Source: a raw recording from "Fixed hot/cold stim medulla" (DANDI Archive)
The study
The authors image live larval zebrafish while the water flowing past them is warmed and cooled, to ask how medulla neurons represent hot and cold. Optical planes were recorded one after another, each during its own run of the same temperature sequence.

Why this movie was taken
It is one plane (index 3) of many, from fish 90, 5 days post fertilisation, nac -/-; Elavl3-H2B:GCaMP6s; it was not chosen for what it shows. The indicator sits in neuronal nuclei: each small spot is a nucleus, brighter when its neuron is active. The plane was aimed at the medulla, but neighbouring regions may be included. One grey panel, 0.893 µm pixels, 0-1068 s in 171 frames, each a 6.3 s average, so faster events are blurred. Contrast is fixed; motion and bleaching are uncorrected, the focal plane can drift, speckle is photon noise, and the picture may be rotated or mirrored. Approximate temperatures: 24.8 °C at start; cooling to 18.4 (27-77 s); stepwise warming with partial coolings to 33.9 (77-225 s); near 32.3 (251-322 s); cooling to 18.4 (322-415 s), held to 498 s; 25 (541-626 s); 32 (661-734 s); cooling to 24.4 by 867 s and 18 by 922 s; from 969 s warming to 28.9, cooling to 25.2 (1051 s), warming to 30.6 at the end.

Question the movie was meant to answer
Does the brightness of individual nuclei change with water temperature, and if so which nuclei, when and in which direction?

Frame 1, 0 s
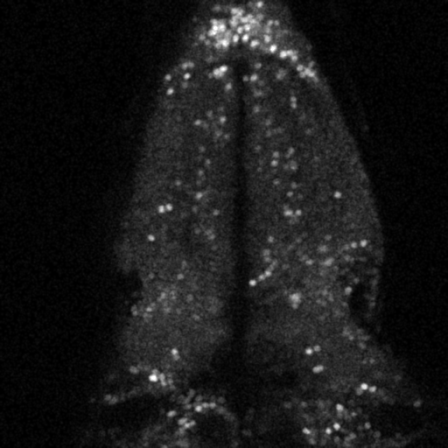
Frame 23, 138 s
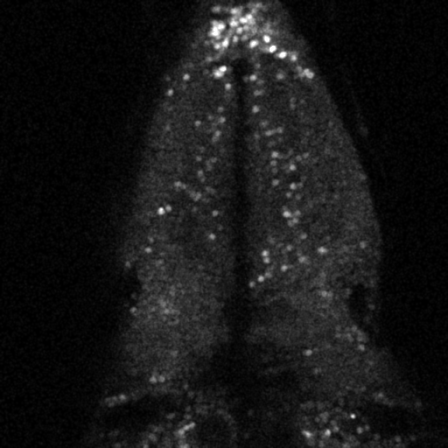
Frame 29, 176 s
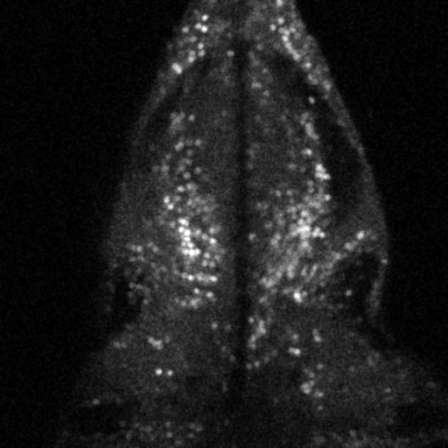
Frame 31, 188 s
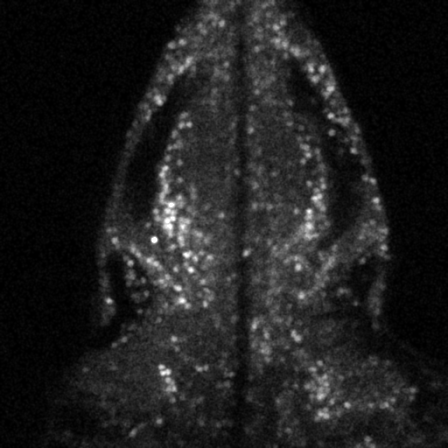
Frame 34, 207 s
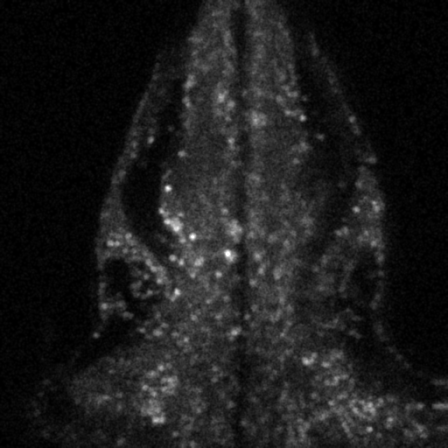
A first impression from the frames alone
Medial hindbrain neurons switch on together on both sides during the first cooling and are off within about 20 s of rewarming. The frames show medial nuclei that are faint at 25 s, clear at 57 s, brightest at 82-88 s and near baseline by 101-107 s, while the outline of the tissue holds. The same depths crossed at 25 °C (553-641 s) give only baseline brightness, so depth alone is a poor explanation. Inference: cold-driven firing. The fast return suggests that the cells follow falling temperature or a threshold, whereas medial cells in another layer stay bright in steady cold. There may be two cold response types.

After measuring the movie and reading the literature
Midline hindbrain neurons light up in cold water
When the water around one baby zebrafish was cooled from 25 to 18 °C, nerve cells in two columns beside the hindbrain midline brightened together and faded as the water warmed; during this one cooling they followed how cold it was better than how fast it cooled.

Cooling the water excites nerve cells in two columns beside the hindbrain midline of one larva. During the first 160 s the recording stays in one dorsal layer. As the water falls from 25 to 18 °C the columns brighten gradually, peak together at 85 s and are back to baseline by about 104 s; the two sides correlate at 0.98.

The change belongs to particular cells. Of nuclei chosen without looking at the cold frames, 38 of 60 medial ones brighten clearly against 28 of 161 lateral ones. The same layer is dim at 25 °C. When focus later slides towards the deeper layer in warm water, at most 9 of 55 responders brighten comparably. The columns are not alone: the apex cluster and the band at the bottom of the picture respond too.

The first reader's inference is partly right. Cold drive is well supported. The quick offset does not show cells that follow falling temperature, because the water was already back at 25 °C. In this cooling, signal follows depth of cooling better than rate in 48 of 49 fitted responders, and in fish 62 the same model wins in 49 of 60 nuclei on frames not used for selection. But the lead over rate models is clear in only 23 of those 49. After about 80 s at 18 °C, 34 of 55 nuclei show under a quarter of their first rise, in a view imperfectly matched in depth. In the drifting planes of fish 90 and in fish 76, level alone fits poorly. Level coding with some adaptation is the best reading, not a settled one, and two cold cell types are not demonstrated.

Repeats are partial. Medial cells that brighten at the first cooling were found in four of four measurable movies, and most of them brighten again later. Without selection, medial bias is clear only in the other planes of fish 90, weak in fish 62 and absent in fish 76; at the third cooling two of four movies show no medial rise.

Cause is untested: no tail, flow or anatomical record was available, so arousal, swimming and colder indicator kinetics may contribute. Averaging to 6.3 s blurs timing but could not create the pattern.

No paper was found for this dataset. Zebrafish neurons excited by lower absolute temperature, mainly in hind- and midbrain, are already reported (PMC10310322), and strong cooling gives a different brain-wide surge (PMC8996001). What is left is the paired midline arrangement, seen in one animal.

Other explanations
1. Cooling-rate or strongly adapting cells (first reader's idea): about 0.25 as the main code. For: weak signal after a long hold (34 of 55 under a quarter) and the regressions in planes 7, 10 and fish 76. Against: the first ramp and fish 62.
2. Threshold on temperature: a threshold near 24 °C is part of the level model and is not separable from a graded response with a high onset. The trace is graded, not a step.
3. Focus drift as the whole cause: about 0.05. For: large layer jumps later and a small structural change in the cold. Against: the same plane is dim at 25 °C, the lateral median is flat, and at most 9 of 55 nuclei brighten comparably when focus moves in warm water. Shift in the opposite direction is untested.
4. Indicator physics in the cold: may add to the size. Against it as the cause: lateral median change is 3% in the same frames.
5. Swimming, arousal or flow change: cannot be tested; no tail or flow record.
6. Two cold cell types: not shown. The first offset came after return to 25 °C, so it does not show transience. In the main movie's other layer the medial signal also falls during steady 18 °C (57.9 to 42.1; 57.4 to 42.6). Fish 62 sustains its response and planes 7 and 10 fall to 0.34-0.46 in one hold but stay at 1.0 and 0.87 in another.

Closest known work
Nearest opened: PMC10310322 (Model discovery to link neural activity to behavioral tasks, eLife 2023; passages read). Same: larval zebrafish, nuclear GCaMP6s, two-photon imaging, temperature. It reports neurons excited by colder absolute temperature (cluster 12), predominantly in hind- and midbrain, and neurons responding to slow cooling (cluster 4). Differs: random laser heating, not flow cooling to 18 °C; the passages read do not describe paired midline columns. Left as new: only that arrangement and the 25-18 °C range, in one fish.

PMC8996001 (tricaine and gradual cooling, 2022; passages read). Same: calcium imaging of cooled larvae, with image drift blamed partly on thermal effects. Differs: anaesthetic cooling, a brain-wide calcium surge, not a selective reversible medial response.

PMC13742151 (mouse parabrachial cold neurons): title and abstract only. Same: cold-responsive hindbrain cells. Differs: species, nucleus, method.

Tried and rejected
Following the same nuclei through all three coolings of the main movie: impossible, the focal plane moves to other layers. Using frames 79-87 as a depth-matched hold: only partly valid, non-responding structure correlates 0.5-0.7 with the templates. Whole-movie regression in drifting planes: reported as weak evidence, against level coding alone. Measuring plane 17: out of focus. Processing as cause: frames are plain 6.3 s averages of one plane, not projections, with fixed contrast; averaging can blur onset and swim bouts and shift times by several seconds, but cannot make a 50 s medial-biased rise. Motion correction was ours, under 1 px here.

